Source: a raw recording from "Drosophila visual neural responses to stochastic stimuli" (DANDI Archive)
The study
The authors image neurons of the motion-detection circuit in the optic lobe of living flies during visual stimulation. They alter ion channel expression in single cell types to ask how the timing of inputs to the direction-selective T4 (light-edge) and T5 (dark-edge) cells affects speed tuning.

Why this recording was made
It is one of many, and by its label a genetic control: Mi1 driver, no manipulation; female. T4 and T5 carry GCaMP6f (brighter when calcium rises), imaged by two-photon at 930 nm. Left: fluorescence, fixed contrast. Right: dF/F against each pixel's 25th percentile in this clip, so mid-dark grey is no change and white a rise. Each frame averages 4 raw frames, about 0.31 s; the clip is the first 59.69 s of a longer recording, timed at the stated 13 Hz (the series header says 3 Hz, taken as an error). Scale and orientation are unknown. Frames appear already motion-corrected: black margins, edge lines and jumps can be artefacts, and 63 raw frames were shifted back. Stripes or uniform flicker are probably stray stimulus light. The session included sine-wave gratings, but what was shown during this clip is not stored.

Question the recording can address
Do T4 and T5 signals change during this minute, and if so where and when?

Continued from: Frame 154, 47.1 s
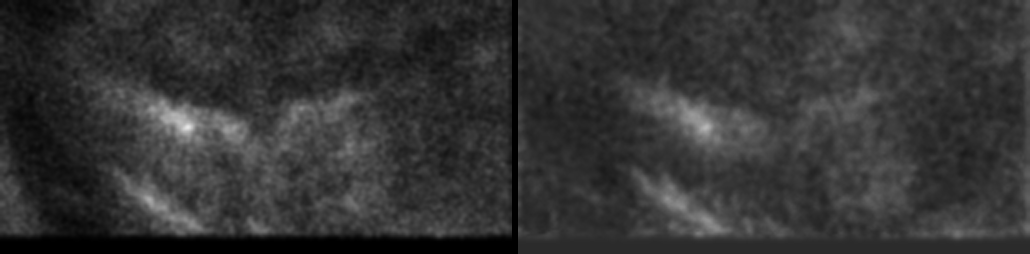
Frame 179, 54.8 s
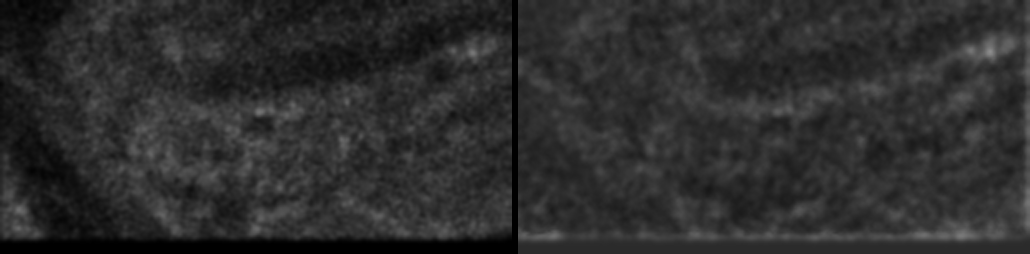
The inward sweep dies out, and two stationary groups of T4/T5 neurites become active in its wake. The leading arm shrinks to one clump by 48.3 s and fades almost in place over the next 2–3 s, with the parallel strip weakening alongside it, again as if sharing one input. At 48.3 s an outer clump and its thin descending process rise around the hollow seen at 25.2 s. The clump holds a moderate level, near 180% dF/F, in the same place until about 49.5 s and then declines, while weaker activity appears out to the field edge. It does not travel and is much weaker than a sweep, so it is probably a sustained local response and not a third outward sweep.

Neurites at the upper border rise from about 50.2 s and stay raised to about 53 s, some 24 s after the same group began its sustained rise at 26.2 s, but at roughly a third of that height. In both cases they follow a sweep by a few seconds or less, so they may receive later and longer-lasting input from the same stimulus. By 54.8 s they are quiet, while the outer upper corner brightens. The sharper band border in that frame suggests that refocusing contributes.

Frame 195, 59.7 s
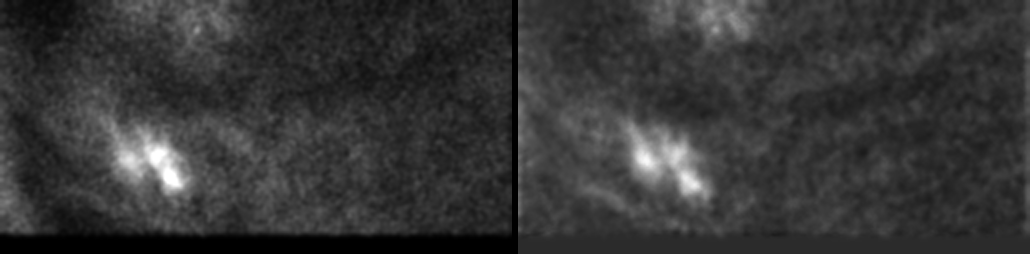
T4/T5 neurites end the clip with one of its strongest calcium rises, in the place where the first sweep began. The outer-corner response of 54.8 s did not develop into a sweep, and by 55.7 s nearly all the tissue is quiet. From 56.3 to about 57.8 s the corner strip returns together with a lower parallel strip, closely resembling the pair at 7.7–8.6 s.

Neurites at the upper border then rise at 58.2 s, strengthen at 58.8 s and stay raised, while others form a moderate, broken ring around a dark hollow, much as at 9.5–10.5 s. At 59.4 s neurites toward the inner margin rise, and by 59.7 s they and their neighbours form an intense, lobed cluster in both fluorescence and dF/F. Its pattern matches the cluster at 11.1 s almost exactly, so a repeat of the first outward sweep is probably starting. The upper-border patch stays nearly in place, so sideways displacement cannot explain the handover.

Three successive patterns thus return in order after about 48.6 s. Such a repeat is hard to get from chance brain movement and points to a cycling stimulus, although no stimulus log confirms it. The onward path falls outside the clip.

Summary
T4 and T5 cells compare inputs arriving with different delays, and from other work their retinotopic arrays respond to moving edges. Here their GCaMP6f reports short, local calcium rises against mostly quiet tissue. Brief patches and a pair of strips came first. From 11.1 to 13.2 s, activity passed outward along a curved band of neurites to the field edge, and a similar outward sweep ran from 23.1 to 25.5 s. Sweeps in the opposite direction crossed the band at 32.6–35.1 s and 44.9–47.1 s, along its upper margin. Between them came stationary responses: a mid-band row at 16–19.4 s and again at 40.3 s, and upper-border neurites at about 26–29 s and, more weakly, 50–53 s. At 59.7 s a cluster rose in the same pattern as at 11.1 s, 48.6 s earlier. Within the sweeps, most groups faded within about a second. Another Mi1 control fly shows the four sweeps in the same order at nearly the same times, so the cause is probably a shared, cycling visual stimulus, although it is not logged.

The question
Yes, T4/T5 signals change during this minute. The clearest changes are the four sweeps along the band, the sustained upper-border cluster at 26–29 s and the cluster at 59.7 s. Each rises in fluorescence and dF/F while other tissue stays near baseline, so uniform stray light cannot explain them. Resting landmarks mostly keep their place during the sweeps, a regular blur about every 0.8 s does not follow them, and their timing is shared with another fly, so tissue movement is an unlikely cause of the sweeps. It still limits exact amplitudes and extents, as do the corrected edges. The movie cannot separate T4 from T5, identify the neuropil or test Mi1's role.

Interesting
1. Direction and depth go together. Both outward sweeps ran deep in the band and both inward sweeps along its upper margin; maps agree within a direction and barely correlate between directions. Neighbouring lobula plate layers tuned to opposite directions, shared by T4 and T5 [PMC5582866], would explain this. Confidence in the separation is high, in the layer identity moderate. Logged motion directions with a structural marker would test it.

2. Within each direction, the first sweep may be a light edge (T4) and the second a dark edge (T5), about 12 s apart. In three other control recordings the background, probably stray stimulus light, is brighter from about 14 to 22 s and 37 to 44 s and darker between. Confidence is low to moderate, since this recording shows that glow poorly. Labelling T4 and T5 separately would decide.

3. Upper-border neurites stayed raised for about 3 s after the second and fourth sweeps, and the mid-band row also responded twice, each about 24 s apart, without travelling. They may have other direction preferences or belong to another neuropil. Confidence is moderate for the timing and low for the cause. Brief local flashes would compare their receptive fields and decay with those of the sweep groups.

